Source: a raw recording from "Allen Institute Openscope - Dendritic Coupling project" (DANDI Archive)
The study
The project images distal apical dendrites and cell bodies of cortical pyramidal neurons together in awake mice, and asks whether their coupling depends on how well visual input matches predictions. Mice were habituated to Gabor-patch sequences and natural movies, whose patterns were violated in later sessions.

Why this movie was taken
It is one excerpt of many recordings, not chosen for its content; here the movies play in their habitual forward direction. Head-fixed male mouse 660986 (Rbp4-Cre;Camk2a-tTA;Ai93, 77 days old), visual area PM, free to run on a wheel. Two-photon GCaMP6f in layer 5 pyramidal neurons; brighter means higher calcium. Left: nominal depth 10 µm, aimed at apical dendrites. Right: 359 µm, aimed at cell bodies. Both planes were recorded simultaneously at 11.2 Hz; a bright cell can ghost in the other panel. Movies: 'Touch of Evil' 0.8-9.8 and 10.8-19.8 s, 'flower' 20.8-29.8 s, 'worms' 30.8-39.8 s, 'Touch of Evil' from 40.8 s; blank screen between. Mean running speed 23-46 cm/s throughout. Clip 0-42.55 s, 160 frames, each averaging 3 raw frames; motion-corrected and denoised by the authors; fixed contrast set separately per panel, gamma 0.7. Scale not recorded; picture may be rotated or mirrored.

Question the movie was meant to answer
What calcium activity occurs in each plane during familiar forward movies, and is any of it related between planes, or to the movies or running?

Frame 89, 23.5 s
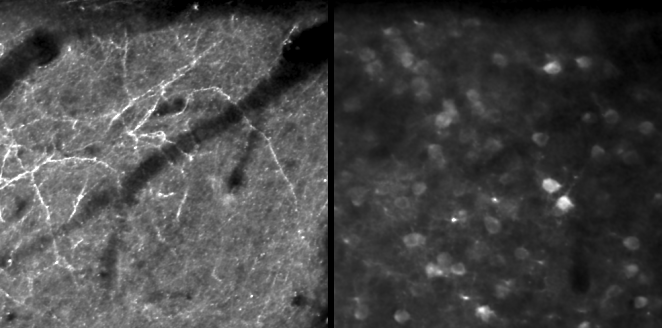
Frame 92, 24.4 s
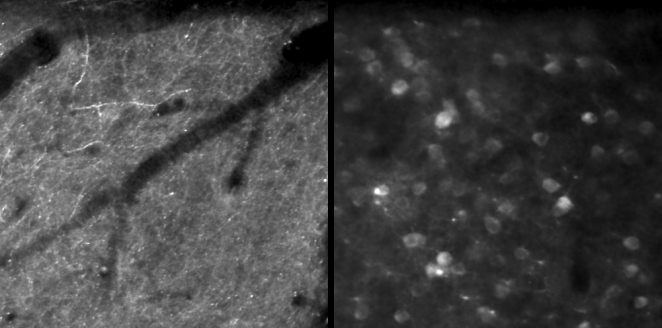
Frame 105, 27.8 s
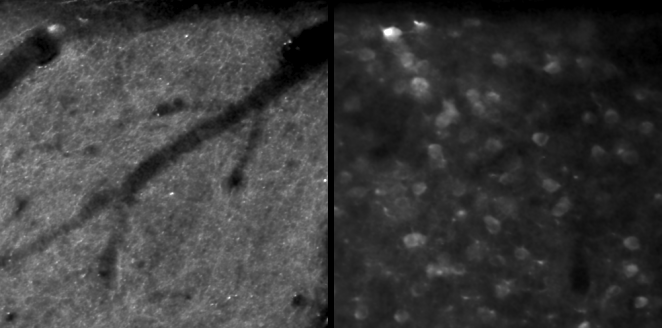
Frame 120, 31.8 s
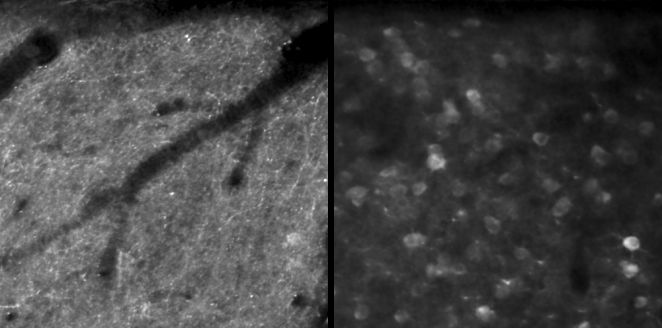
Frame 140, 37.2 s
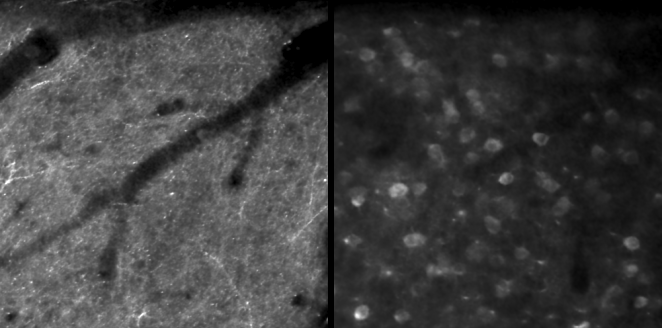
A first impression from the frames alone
A soma that joins 'Touch of Evil' onsets bursts at the 'worms' onset while the tuft plane stays almost silent. This cell brightens in the 'Touch of Evil' volleys (2.1, 11.5-12.0 and 41.5 s), when tufts load widely. It is at least as bright at 31.6-31.8 s, with short processes visible, yet tuft filling is weak and diffuse until about 32.1 s. It does not brighten at the 'flower' onset. Comparing one soma across films is sharper than comparing population means, because cell identity and focus are held constant. Inference: the visual input at the 'worms' onset may drive the soma through basal or proximal inputs without the tuft drive or disinhibition needed for distal calcium. If so, film context gates coupling. No tuft has been assigned to this soma, so its arbor may lie elsewhere.

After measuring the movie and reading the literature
'Silent' tuft plane holds some coupled branches
One deep brain cell fires at the start of two of three films as reported, and at the one film start where the surface looked silent, a few thin surface branches that probably belong to it lit up too, so its whole tuft was probably not silent, though part of it may have been.

The first reader followed one deep soma across films and saw it fire at the 'worms' onset while the plane of apical tufts above looked nearly empty. If that were this cell's own tuft staying silent, film content would be deciding whether body and tuft are coupled.

What cannot be done comes first. No dendrite can be traced here, and the case rests on one cell and one large 'worms' event. The fairest available test, choosing branches without sight of that event, gives a lower branch-to-soma ratio at 'worms' (0.07-0.10) than at 'Touch of Evil' (0.21-0.28). An earlier equal ratio used a mask chosen with the event and is withdrawn.

The soma part is right. It rises by 2267-2405 at three of three 'Touch of Evil' onsets, 2611 at 'worms', and 74 at 'flower'. Two days later it fires at 'Touch of Evil' (1699), weakly at one of two 'worms' onsets (417, 68), and at neither 'flower' onset.

The tuft part is more mixed than the first reader thought. The surface as a whole is dim at 31.3-31.6 s and fills half a second later. Yet 4 of 18 branch clusters, chosen blind, load fully at 'worms' with the soma. The same procedure on five other 'Touch of Evil' somata that are quiet at 'worms' finds branches that are quiet too (0.02-0.08 of their 'Touch of Evil' size, against 0.31 for this cell). The map of correlated branches returns two days later, beyond any of 80 shifted controls, and no other deep site active at that moment fits the four main segments. So a wholly silent tuft is unlikely.

A partly silent one remains possible. Fourteen of 18 clusters stay below half size, and three of the darkest also follow the soma on day 79. In the weak day-79 'worms' event the branches hardly move (22 on 416), although a smaller event at 28.9 s did load them (83 on 272). Because many cells fire together at 'Touch of Evil', these dark branches may simply be other cells' tufts. I think that likelier (about 0.6 that no gating is needed), but it is inference. Running also slows near the event.

Large somatic events shared with the tuft, and small ones fading, are what PMC6974354 reports for layer 5 of V1; nothing beyond it is demonstrated. No paper on this dataset was found. Seen: co-activity of soma and some branches. Untested: branch ownership and any mechanism.

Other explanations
1. Partial film-dependent gating: part of this cell's tuft loads less at 'worms'. About 0.15. For: blind ratio, 14 of 18 clusters, day-79 weak event. Against: many tufts share 'Touch of Evil' onsets, so dark clusters may belong to others; a single large event.
2. Whole tuft silent at 'worms' (the reader's reading): about 0.05. Against: 4 of 18 blind clusters load fully, controls do not.
3. The true tuft lies outside the field or plane, and A-D belong to unseen co-active cells: about 0.15. For: no tracing; not all somata beneath are visible. Against: match over two sessions and no other deep site fits.
4. Artefact, about 0.05: a real soma ghost exists at superficial (153,98), r up to 0.94, and was masked where pixels were counted. A-D lie elsewhere and deep signal under A follows the soma poorly (r 0.28). Averaging of three frames (0.27 s), the authors' denoising, shrinking and 8-bit display could blur timing and weaken thin branches, but cannot readily place repeated spots at four sites on two days. Excerpting matters more: one large 'worms' event is all there is.
5. Running: 23-46 cm/s throughout; the slow bin (about 31.5-33.6 s) begins near the 'worms' event, so film and movement cannot be fully separated.

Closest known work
PMC6974354 (opened; Francioni 2019) is nearest: in mouse V1 layer 5, tuft, trunk and soma transients are highly coupled, almost all tuft events appear in the soma, small somatic events often fade before the tuft, and visual stimulation and locomotion do not change this. Same: large somatic events with tuft branches active together. Differs: PM, film onsets, one untraced neuron; there, traced neurons and gratings. What is left as new: nothing demonstrated; only the untested possibility of partial film-dependent loading.
PMC10860604 (passages read): compartment differences across populations, not within a neuron; argues coupling may vary with context.
PMC8397750 (passages read): V1 neurons respond to a repeated movie in time-locked episodes with changing gain; somata in V1 only.
PMC10192216 (abstract only): companion dataset.

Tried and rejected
Equal branch/soma ratio from a mask chosen with the 'worms' event: withdrawn as circular after a check. Raw correlation map: its maximum was the soma's ghost; masked and background-subtracted instead. Selection inside the worms window alone mostly returns other cells' branches (held-out r median -0.01) but includes part of A, held-out r 0.82 and 0.66. Of pixels loading at all three 'Touch of Evil' onsets 7.8% load early at 'worms', against 1.3% of others. Day-79-only masks are mixed with other cells. In the blind control list, seeds (159,109) and (200,230) were set aside: the first is this soma's own edge process, the second brightens mainly at 'flower' and has almost no 'Touch of Evil' branch signal; output was cut off after (241,13), so further control seeds were not seen. Branch leading soma by one 0.27 s frame at 'worms' not interpreted. Population onset ratios in four film clips: too dependent on state to use. One registration script failed and was redone.

